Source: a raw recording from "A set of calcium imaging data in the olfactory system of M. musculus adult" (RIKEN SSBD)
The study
Two-photon GCaMP imaging in living adult mice of sensory neurons, their axon terminals in olfactory bulb glomeruli, and mitral/tufted cells, comparing activity during different nasal airflows and during odors at several dilutions.

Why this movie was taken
It is one trial of a series with guaiacol or acetophenone under periodic (artificial sniffs) or continuous airflow. Here, acetophenone 1:100 with continuous airflow (both inferred from labels); the odor itself may be pulsed. Signal is from mitral/tufted cells, inferred to be their dendrites in glomeruli; GCaMP brightens as calcium rises. Both panels show the same 509 x 24 µm strip, 0.66 µm per pixel, enlarged 3x. Top: fluorescence (gray). Bottom: dF/F against the mean of 47-52 s: black no change, red +30%, yellow +80%, white +150% or more, blue -25%, cyan -50%. Each of 207 frames averages 3 scans, 0.106 s apart, covering 47.0-68.8 s of a 76 s recording. Odor onset is not recorded; about 54 s is inferred from other sampled trials. Detector offset is not subtracted; there is no motion or bleaching correction.

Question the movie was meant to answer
Does mitral/tufted calcium change around odor delivery under continuous airflow, and if so where, when and in which direction?

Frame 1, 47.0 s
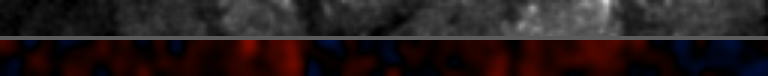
Mitral and tufted cells, the output neurons of the olfactory bulb, appear to be near rest here, with only weak, patchy calcium fluctuations. Each typically sends one apical dendrite into a single glomerulus, where its tuft receives glutamate from sensory axons that share one odorant receptor. Periglomerular and short-axon cells shape that input, partly through GABA, so an odor can either excite or suppress a given glomerulus's output. GCaMP reports the net calcium in the tufts. The strip seems to cross several such tufts: mottled patches roughly 50-70 µm wide, a plausible glomerular size, separated by darker gaps. The brightest patch may simply hold more indicator or more dendrite, or have higher resting calcium.

Sniffing normally delivers odor in pulses and also drives airflow-sensitive sensory neurons. Steady flow removes that rhythm, so the trial asks what acetophenone does without it.

Now, probably about 7 s before odor, several patches, including the brightest, sit slightly above their 47-52 s mean, by less than about 30%, while tissue near one end of the strip lies slightly below. This could be spontaneous or airflow-driven activity, but one frame cannot separate that from photon noise or slight tissue movement.

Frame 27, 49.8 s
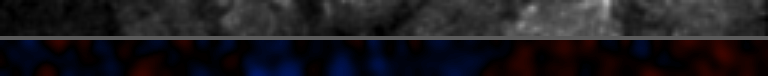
One glomerulus's mitral/tufted dendrites show a calcium fluctuation of their own before the inferred odor time. A patch about 60 µm wide, next to the wide dark gap, mostly sits 5-10% above its mean until about 48.2 s. It falls about 8% below by 48.4 s, returns briefly above at 48.9-49.1 s, then dips 5-9% below again before nearing its mean at 49.8 s. The whole patch changes together within its own borders, so photon noise is unlikely. The bright landmarks elsewhere stay put, which argues against sideways movement, though a small local focus shift is possible.

Cells sharing a glomerulus are known to be coupled by gap junctions and shared excitation, which probably explains the coordination. The brightest glomerulus also swings as a unit, about 8% down at 48.2 and 48.9-49.0 s and 8% up at 49.5 s. The patch across the gap sometimes moves opposite to the first, but too weakly to infer lateral inhibition. Elsewhere changes are mostly within a few percent. A later odor response must exceed these irregular swings, and no low phase here is odor-driven suppression if the inferred onset is right.

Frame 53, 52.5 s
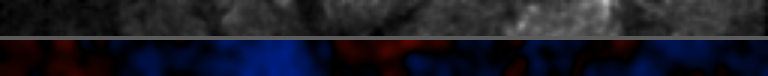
Still before the inferred odor time, several glomeruli's mitral/tufted dendrites rise and dip on their own schedules, with no sustained change shared across the strip. The tuft noted earlier sinks to about -10% near 49.9-50.0 s, then joins a rise of about 8% at 50.6-50.7 s with the tuft across the wide dark gap, while the brightest glomerulus is slightly low. The rise across the gap peaks near 11% at 50.9 s and appears next in the tuft beside the brightest one, about 9% at 51.1-51.2 s. The brightest glomerulus dips by 51.6 s, rises about 9% at 51.8-51.9 s and is near its mean at 52.1 s. The first tuft is about 10% low at 52.5 s, a dip too new to call lasting.

These swings differ in sign and time, so a global change in illumination is unlikely. Most fill single patches, probably from input and local GABA shared within each glomerulus. The rise that passes from one tuft to its neighbor over about 0.3 s suggests that excitation can also spread between neighbors, or that slow local movement contributes. The two tufts flanking the gap show no consistent opposition. A single patch-wide dip is therefore not evidence of odor suppression.

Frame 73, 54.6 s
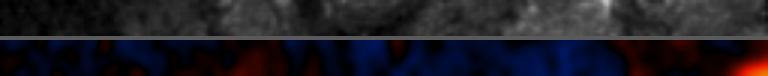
Mitral/tufted dendrites at the far end of the strip, beyond the patch flanking the brightest glomerulus, have probably begun the first strong calcium rise. At 54.3-54.5 s they sit near or slightly below their mean; by 54.6 s a compact area, cut off by the field edge, exceeds it by roughly 40-50%, well above the earlier swings of about 10%. Landmarks hold their positions, so sideways movement is unlikely, but one frame cannot exclude a local artifact or a spontaneous burst. The timing fits the inferred odor onset. If this is acetophenone, sensory axons entering that glomerulus are probably releasing glutamate and depolarizing the tufts without a sniff rhythm to pace them.

Elsewhere there is no matching response. The dip seen at 52.5 s had faded by 52.8 s, confirming it was transient. Several tufts brighten weakly together at 53.9 s, but the rise also covers the dark gap and is gone by 54.3 s, so a brief focus shift could explain it. The brightest glomerulus's present low is no deeper than its dip at 53.2 s.

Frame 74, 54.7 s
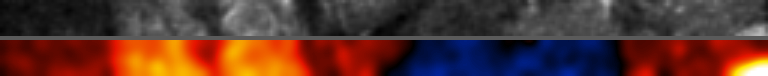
Acetophenone has probably now reached the epithelium: mitral/tufted dendrites in at least three glomeruli are strongly excited, while others are not. Within one 0.1 s frame, two adjacent tufts, each about 60 µm wide and at the opposite end from the first responder, jump from near their mean to roughly 50-70% above it. The far-end tuft, which led by a frame, now exceeds about 150%. This supports the earlier odor reading and makes an isolated local artifact unlikely; landmarks also hold their places.

So abrupt a rise suggests synchronized glutamate release from sensory axons, perhaps boosted by excitation shared within each glomerulus. The far-end lead may reflect a more sensitive receptor or stronger input. Weaker rises around the active tufts could come from modest activation or out-of-focus neurites.

The brightest glomerulus and the tissue toward the middle of the strip stay slightly below their means, much as at 54.6 s. They are spared, but suppression is not shown.

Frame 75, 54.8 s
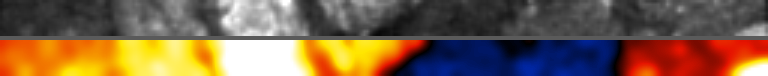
Acetophenone, if the inferred onset is right, is now recruiting more glomeruli and driving those already active harder, still within about 0.1 s per step. Of the adjacent pair, the mitral/tufted tuft nearer the middle climbs past 150% above its mean and is now the brightest structure in the strip, while its partner reaches roughly 100%. The next tuft inward rises from under 20% to about 70% on average, and near 90% in places, with its processes standing out in the raw fluorescence, so its earlier weak rise was probably the start of its own response rather than stray light. The dim tissue at the outer end also rises, to about 60%, perhaps partly from out-of-focus neurites.

The glomerulus that was brightest at rest moves the other way, from about 5% below its mean at 54.6 s to 10% below now, just past its deepest pre-odor dips. The tissue beside it falls from about 3% to 9% below. Sharp borders against active neighbors rule out a global brightness change and fit receptor-specific input. Lateral GABA inhibition or reduced excitation may be starting here, but two frames cannot show that it lasts.

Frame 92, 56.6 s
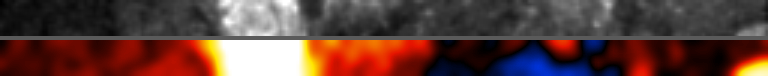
Acetophenone, if the onset is right, now drives its glomeruli in repeated pulses about 0.6 s apart. The outer partner's mitral/tufted dendrites peak near 140% above their mean at 54.9 s, then near 105-115% at 55.6 and 56.2 s, falling to about 30% or less between and 17% at 56.6 s; the dim outer tissue follows. The far-end responder peaks 0.1-0.2 s before the partner from the second pulse, and the tuft inward of the strongest one 0.2-0.3 s after it. Glomeruli are known to differ in response latency within one inhalation (PMC6597857). The strongest tuft pulses too, but dips only to about 130%.

No such rhythm existed before odor. In matched periodic-airflow trials these tufts already swing every 0.6 s in clean air, so continuous flow with pulsed odor fits better than mislabeled sniffs. The broad tuft beside the far-end responder averages nearly 60% at 55.1 s and is within 10% of its mean by 55.7 s, suggesting adaptation or inhibition.

The spared glomerulus averages 10-13% low for the first second, outlasting its pre-odor dips. Its core then stays 10-20% low while a small part rises past 20%, so local suppression is likely alongside weak local excitation.

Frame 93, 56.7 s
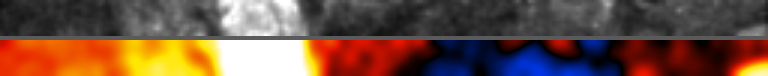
The outer partner glomerulus's mitral/tufted signal returns within one 0.1 s frame, from about 17% to nearly 80% above its mean, and the dim tissue beyond it rises with it from 10% to about 43%. This is the fourth pulse, and renewed glutamate release could lift calcium this fast. Each preceding fall took about 0.3-0.4 s, so fast rise and slower decay have the shape expected when GCaMP reports a brief burst of firing. The tuft inward of the strongest one slips from about 35% to 22%, as it did while the partner rose in the last two cycles, so the two are offset in time rather than trading places at random.

A focus shift is a weaker explanation: bright landmarks move by well under a micrometer, and before odor they showed no 0.6 s change in position or sharpness. The strongest tuft regains more than 150%, though the saturated scale hides its full height, and the far-end responder holds near 60-65%. Acetophenone drive, if the onset is right, thus probably continues. The spared glomerulus's core averages about 18% below its mean; this low persists, though its source is unproven.

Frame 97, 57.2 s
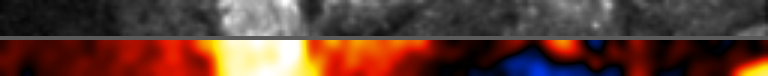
Acetophenone, if the onset is right, still drives the main glomeruli, with a pulse every 0.6 s riding on a sustained response. The outer partner tuft peaks near 100% at 56.8 s and falls to about 23% by 57.2 s, its fourth low. The strongest tuft's dips are deepening: it reaches about 107% at 57.1 s before partly recovering. The interval equals the artificial sniff period used in matched periodic-airflow trials, which favors odor delivered in pulses over the animal's own breathing.

The tuft inward of the strongest one peaks near 50-60% at 57.1 s, about 0.2 s after the partner, as its processes sharpen. The far-end responder bottoms near 20% at 57.1 s and is already recovering by 57.2 s, ahead of the partner. The glomeruli therefore keep a repeated order rather than alternating loosely, as expected if their sensory inputs or local inhibition impose different delays.

The low within the spared glomerulus shrinks as its neighbor peaks, yet a core remains roughly 10-18% below its mean. Suppression of that core is likely, but it waxes and wanes with each pulse, and lateral inhibition has not been separated from reduced excitatory input.

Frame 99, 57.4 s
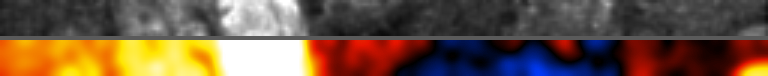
The outer partner glomerulus's mitral/tufted dendrites start another cycle of the rhythm, about 0.6 s after their last rise. The strongest tuft recovers first, passing 150% by 57.3 s. The partner is still near 23% then, but jumps to roughly 97% at 57.4 s, and the dim outer tissue climbs from about 20% to 60%. Acetophenone input, if the onset is right, is still exciting them, most simply through a new pulse of glutamate release from sensory axons. The repeated lead of the strongest tuft over its partner is an unlikely result of one focal plane rocking, which would move both at once.

The tuft inward of the strongest one slips from about 40% to 20%, repeating its fall at 56.7 s, while the far-end responder, having risen before the partner, holds near 50-57%. In the spared glomerulus the low, 15-20% in its core, spreads toward mid-strip, beginning at 57.3 s before the partner jumps. This coincides with the strongest tuft's recovery, so lateral GABA inhibition driven by that tuft is possible. Reduced excitatory input at that phase would look the same, and the pixels cannot choose between them.

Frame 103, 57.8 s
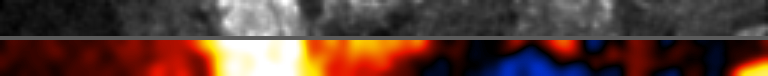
Acetophenone-responsive glomeruli, if the onset is right, complete another cycle, with their mitral/tufted dendrites out of step by repeated delays. The outer partner tuft fades from nearly 100% to 20% above its mean over 0.4 s, and the outer tissue falls to about 8%. This slow fall after a one-frame rise resembles a calcium transient clearing after a glutamate pulse. The strongest tuft and far-end responder dip at 57.6-57.7 s and rebound by 57.8 s, while the partner is still falling. They also recovered first last cycle, so their lead probably reflects stronger or earlier receptor input.

The tuft inward of the strongest one peaks near 55-60% at 57.6-57.7 s, about 0.2-0.3 s after the partner, with sharper processes. A delayed excitatory input or release from inhibition could cause this lag; a shifting focal plane fits poorly because the tufts are staggered rather than simply opposite. The low in the spared glomerulus shrinks and regrows with the cycle, its core easing from about 16% to 5-8% below the mean before returning to 13%. Any local suppression is therefore strongly modulated by each pulse rather than constant.

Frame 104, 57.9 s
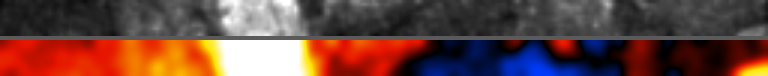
The outer partner glomerulus's mitral/tufted dendrites fire up again, starting another cycle about 0.5-0.6 s after the last. In one frame their calcium signal climbs from about 20% to 50% above its mean, and the dim outer tissue from about 7% to 30%. The strongest tuft had already begun recovering by 57.8 s, so it leads again and now passes 150%; the far-end responder holds near 46%.

The tuft inward of the strongest one slips from about 42% to 27%, and the low in the spared glomerulus deepens to 20% in its core and spreads toward mid-strip, repeating the combination seen at 57.4 s. Lateral GABA inhibition locked to each excitatory pulse could produce this, as could input that reaches these tufts at another phase.

No 0.6 s rhythm was present before the inferred odor onset, although the spared glomerulus was then the brightest and would have revealed breathing-linked focus changes. Matched periodic-airflow trials show it clearly in clean air. Together these favor continuous airflow carrying pulsed acetophenone. The spared glomerulus's cyclic low is then probably neural, but its mechanism is not established.

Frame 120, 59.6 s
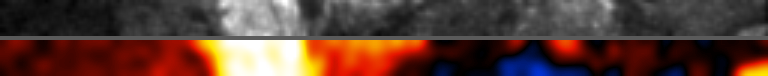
Acetophenone, if the onset is right, still drives its glomeruli about 5 s after the first rise, and two slow trends now underlie the pulses. The outer partner glomerulus's mitral/tufted dendrites keep cycling every 0.6 s: they peak near 90-100% above their mean at 58.0, 58.6 and 59.2 s and fall to about 16-21% at 58.4, 59.0 and 59.6 s, with the outer tissue following. The edge-cut far-end responder, by contrast, is adapting: its peaks have declined from about 100% at the start to about 45-50%, while the strongest tuft's raw peaks shrink only modestly. Glutamate input to mitral/tufted cells is known to adapt in some glomeruli but not others (PMC8059884).

Within each cycle the order is fixed. The far-end and strongest tufts dip first, near 58.2, 58.9 and 59.4-59.5 s, the partner later, and the tuft inward of the strongest one peaks during the first group's dip.

The spared glomerulus is not uniform: a small part has climbed gradually to about 40% at its highest, while the core swings between roughly 15% below its mean and, at 58.8-58.9 s, no deficit. Its suppression is therefore phasic and partial, coexisting with slowly recruited dendrites.

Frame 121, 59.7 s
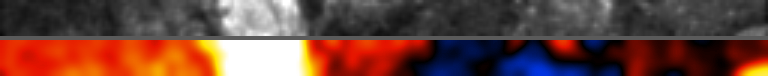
The outer partner glomerulus's mitral/tufted dendrites start another cycle, roughly 0.5 s after their last high. Their signal jumps in one frame from about 16% to 46% above its mean. The dim outer tissue climbs from below 10% to about 36%, brightening diffusely without visible displacement. A fresh pulse of glutamate from sensory axons could do this, with the outer tissue's rise coming from its own neurites or from out-of-focus light. The strongest tuft, already high, moves more uniformly past 150%; the far-end responder, having started first, is near its own peak at about 43%.

At the same time, the tuft inward of the strongest one slips from about 39% to 25%, and the spared glomerulus's low deepens to about 16% in its core and spreads toward mid-strip. This combination also appeared at 57.4 and 57.9 s and holds the same place in the cycle each time. Phasic GABA inhibition following each pulse, or excitatory input arriving half a cycle later in those tufts, could produce it. Acetophenone drive, if the onset is right, continues; the cyclic low is reproducible, but inhibition as its cause remains unproven.

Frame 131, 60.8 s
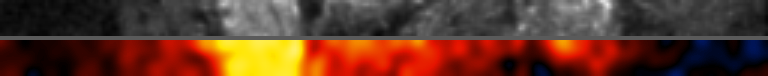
Acetophenone drive, if the onset is right, may be starting to fade, with the rhythm still riding on it until now. The outer partner glomerulus's mitral/tufted dendrites complete two cycles, reaching about 90-100% above their mean at 59.8 and 60.4 s and falling to roughly 20% at 60.2 and 60.8 s.

By 60.8 s the strongest tuft has dropped to about 87%, below its earlier lows of 107-120%. The far-end responder has fallen to its mean, when its earlier lows stayed above 10%, and its last peak reached only about 35%. The outer tissue is almost at its mean. Weakening glutamate release, receptor adaptation or odor offset could explain this. The tuft inward of the strongest one is still raised, as usual when the others dip, so one deep trough cannot yet establish a decline.

The spared glomerulus's low returns at 60.2-60.4 s, about 12-13% in the core, then gives way to a slight rise by 60.7-60.8 s, and its brightest part reaches about 46%. Loss of suppression together with the excitatory trough would be expected if both depend on the same odor pulses.

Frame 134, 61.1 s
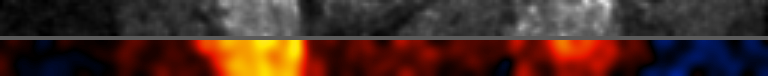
Acetophenone drive, if the onset is right, is probably ending, because mitral/tufted calcium now falls in several glomeruli without the usual rebound. The strongest tuft slips to about 65% above its mean, while the tuft inward of it drops from about 35% to 9% over roughly 0.3 s. That tuft normally peaked while its neighbors dipped, so this shared decline points to lost drive and strengthens the fade suggested at 60.8 s. The outer partner, due to rise again near 61.0 s, stays below 10%, so glutamate pulses may have stopped, though one missed beat is thin evidence.

The far-end responder settles about 3-5% below its mean, and the dim outer tissue briefly dips by a similar amount. These lows are too small to separate from earlier spontaneous dips.

The spared glomerulus keeps its sharp bright points, averages about 20% above its mean, with its brightest part near 40-45%, and has lost the low in its core, which is now about 13% up. Relief from inhibition and late excitation within that glomerulus both fit.

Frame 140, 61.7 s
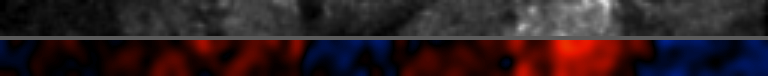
Acetophenone drive, if the onset is right, has probably ended, because the strongest tuft's mitral/tufted dendrites lose nearly all their extra calcium without a rebound. Their signal falls from about 65% above its mean to about 7% over 0.6 s, slowing briefly near 61.4 s. Such a decline fits calcium clearance and GCaMP decay once glutamate release stops. Bright points in the spared glomerulus stay sharp and fixed, so a focus change is an unlikely cause.

The outer partner misses a second expected beat, staying near 4-9%. The spared glomerulus also stops its large swings, averaging about 14-22% above its mean, with its brightest part at 30-47%. Breathing should not stop with the odor, so this favors a rhythm carried by odor pulses, though the quiet stretch is short.

The tuft inward of the strongest one settles within about 4% of its mean, and the far-end responder and the broad tuft beside it lie about 5-8% low. Post-odor inhibition is possible in the latter pair, but these lows are small.

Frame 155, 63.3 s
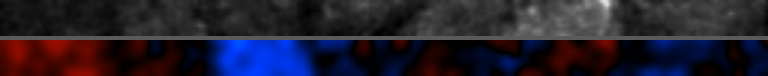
The glomerulus that responded most strongly now goes into an undershoot, probably because its mitral/tufted dendrites are inhibited or less active after the odor. Its signal crosses from about 7% above its mean to 9% below by 62.0 s. It then sinks more slowly to roughly -20% by 62.8 s and -22% at 63.3 s. The low fills the whole tuft and stops at its borders while neighboring landmarks stay put, so a focus shift or general bleaching is unlikely. A matched continuous-airflow trial repeats it in the same tuft. Lingering GABA release, afterhyperpolarization or depressed sensory input could each do this. Suppressed mitral/tufted calcium has elsewhere usually accompanied reduced glutamate input (PMC8059884), so weaker excitation deserves equal weight with inhibition. The low is twice as deep as the tuft's pre-odor dips and already lasts over a second.

The outer partner stays within about 7% of its mean with no renewed large cycles, supporting a rhythm carried by odor pulses. The spared glomerulus sinks from about 18% to near its mean, the tuft inward of the strongest one stays within about 5%, and the dim outer tissue begins to brighten slightly, to about 10%, at 62.4 and 63.3 s.

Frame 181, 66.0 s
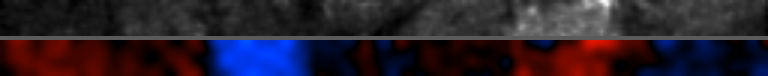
The most strongly excited glomerulus stays suppressed after the odor, if the inferred timing is right. Its mitral/tufted dendrites hold about 20-25% below their pre-odor mean from 63.3 to 66.0 s, with only a slight, unsustained easing to about 18% at 65.5-65.7 s. The low has now lasted about 4 s, longer than any pre-odor dip. It still fills the tuft to its borders while most neighbors sit near or above their means, which argues against general bleaching. To fall this far, these cells probably had tonic calcium before odor that is now reduced. Lingering GABA inhibition, slow afterhyperpolarization or depressed sensory input could each keep it low.

The outer partner stays within about 12% of its mean without its former large cycles. The far-end responder and the broad tuft beside it remain about 5% low. The dim outer tissue now averages about 7% up with faint ripples near 0.6 s apart, so a trace of rhythmic input or movement may persist there. The spared glomerulus climbs from about 3% to 17% by 65.1 s, drops to 8% at 65.6 s and partly recovers. Its bright points sharpen and soften in step, so focus may contribute; rebound excitation is unproven.

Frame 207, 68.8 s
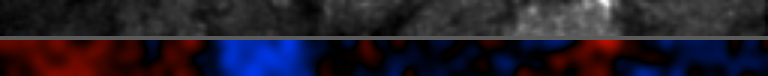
The most strongly excited glomerulus is probably beginning to come out of its post-odor suppression, but slowly. Its mitral/tufted dendrites average about 22% below their pre-odor mean at 64-65 s and about 18% by 67-68 s. Within that drift they jump to about -11% for a single frame at 67.8-67.9 s, then return to about -18% by 68.4 and 68.8 s. The low has therefore outlasted the excitation's end by nearly 7 s. A gradual lift argues further against bleaching and fits fading GABA inhibition, slow afterhyperpolarization or returning spontaneous input. The spared glomerulus brightens in the same frame, so that jump may be focus or movement rather than recovery.

The outer partner stays within about 10% of its mean without large cycles, the far-end responder remains about 5% low, and the outer tissue is mildly raised, by about 8%. The tuft inward of the strongest one rises about 12% briefly at 66.6 s, like its pre-odor swing.

If the inferred onset is right, acetophenone excited selected glomeruli in pulses, transiently lowered the spared one, and left the strongest below baseline. Continuous airflow with pulsed odor fits best, but the inhibitory mechanism remains unproven.

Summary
Mitral/tufted dendrites in a glomerulus share glutamatergic input from sensory axons that express one odorant receptor, and local GABA circuits shape that input. From 47.0 to 54.5 s, individual tufts showed irregular, mostly patch-wide calcium swings of about 10%, probably spontaneous. At 54.6 s the far-end tuft rose. By 54.7-54.8 s at least three more glomeruli had joined it, while the resting-brightest glomerulus and tissue toward mid-strip fell about 10%, consistent with receptor-specific acetophenone drive. Excitation then came in ten pulses 0.6 s apart, in a fixed order: far-end and strongest tufts first, the outer partner next, the tuft inward of the strongest last. The far-end pulses shrank from about 100% to 35%, the partner's stayed near 90-100% after the first few, and the broad tuft beside the far-end responder was within 10% of its mean by 55.7 s. From 60.8 to 61.7 s excitation collapsed and the large cycles stopped, probably as odor input ended. The strongest tuft crossed below its mean by 61.9-62.0 s, reached -20 to -25%, and was still about 18% low at 68.8 s.

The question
Yes for this trial, with odor timing inferred. Calcium rises rapidly in selected glomeruli at 54.6-54.8 s, far beyond pre-odor swings, and the rise ends at 60.8-61.7 s. A second trial with the same labels shows the same tufts, onset within about 0.1 s, pulses and undershoot. Decreases occur twice. The spared glomerulus averages 10-13% low in the first second, beyond its pre-odor swings; afterward its core averages about 11% low but recovers within many cycles (58.7 s) while a small part rises to over 40%. This low recurs in the matched continuous trial and is deeper in two periodic ones. The strongest tuft then undershoots (62.0-68.8 s). The continuous label is supported: there is no 0.6 s rhythm before odor here, whereas matched periodic trials show it strongly in clean air. No odor-free trial was checked, so acetophenone as the cause remains inferred.

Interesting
1. Pulses at exactly the artificial sniff interval appeared only during the response, with delays between glomeruli constant to about 0.02 s and repeated in the matched trial. This most simply means that odor was delivered in 0.6 s pulses within continuous flow. Confidence that it is neural is high, because landmarks move under half a micrometer and show no such rhythm before odor. Faint ripples persist afterward only in the dim outer tissue. Recording the odor valve and respiration would settle the source.

2. The strongest responder alone showed a deep undershoot, outlasting excitation by nearly 7 s. It could mean lingering GABA inhibition, afterhyperpolarization or depressed sensory release. I am confident in the low itself, which repeats in matched trials, but not in its mechanism. Sensory-terminal imaging and local GABA-receptor block would test it.

3. Adaptation differed between glomeruli given the same odor: the broad tuft faded within a second, the far-end tuft shrank over seconds, and the strongest tuft and its partner held up. Glutamate input adapts differently across glomeruli in other work (PMC8059884), so this may arise before the mitral/tufted cells, though feedforward inhibition is not excluded. Confidence in the difference is fairly high, in the cause low. Paired imaging of axon terminals and mitral/tufted tufts across dilutions would locate it.

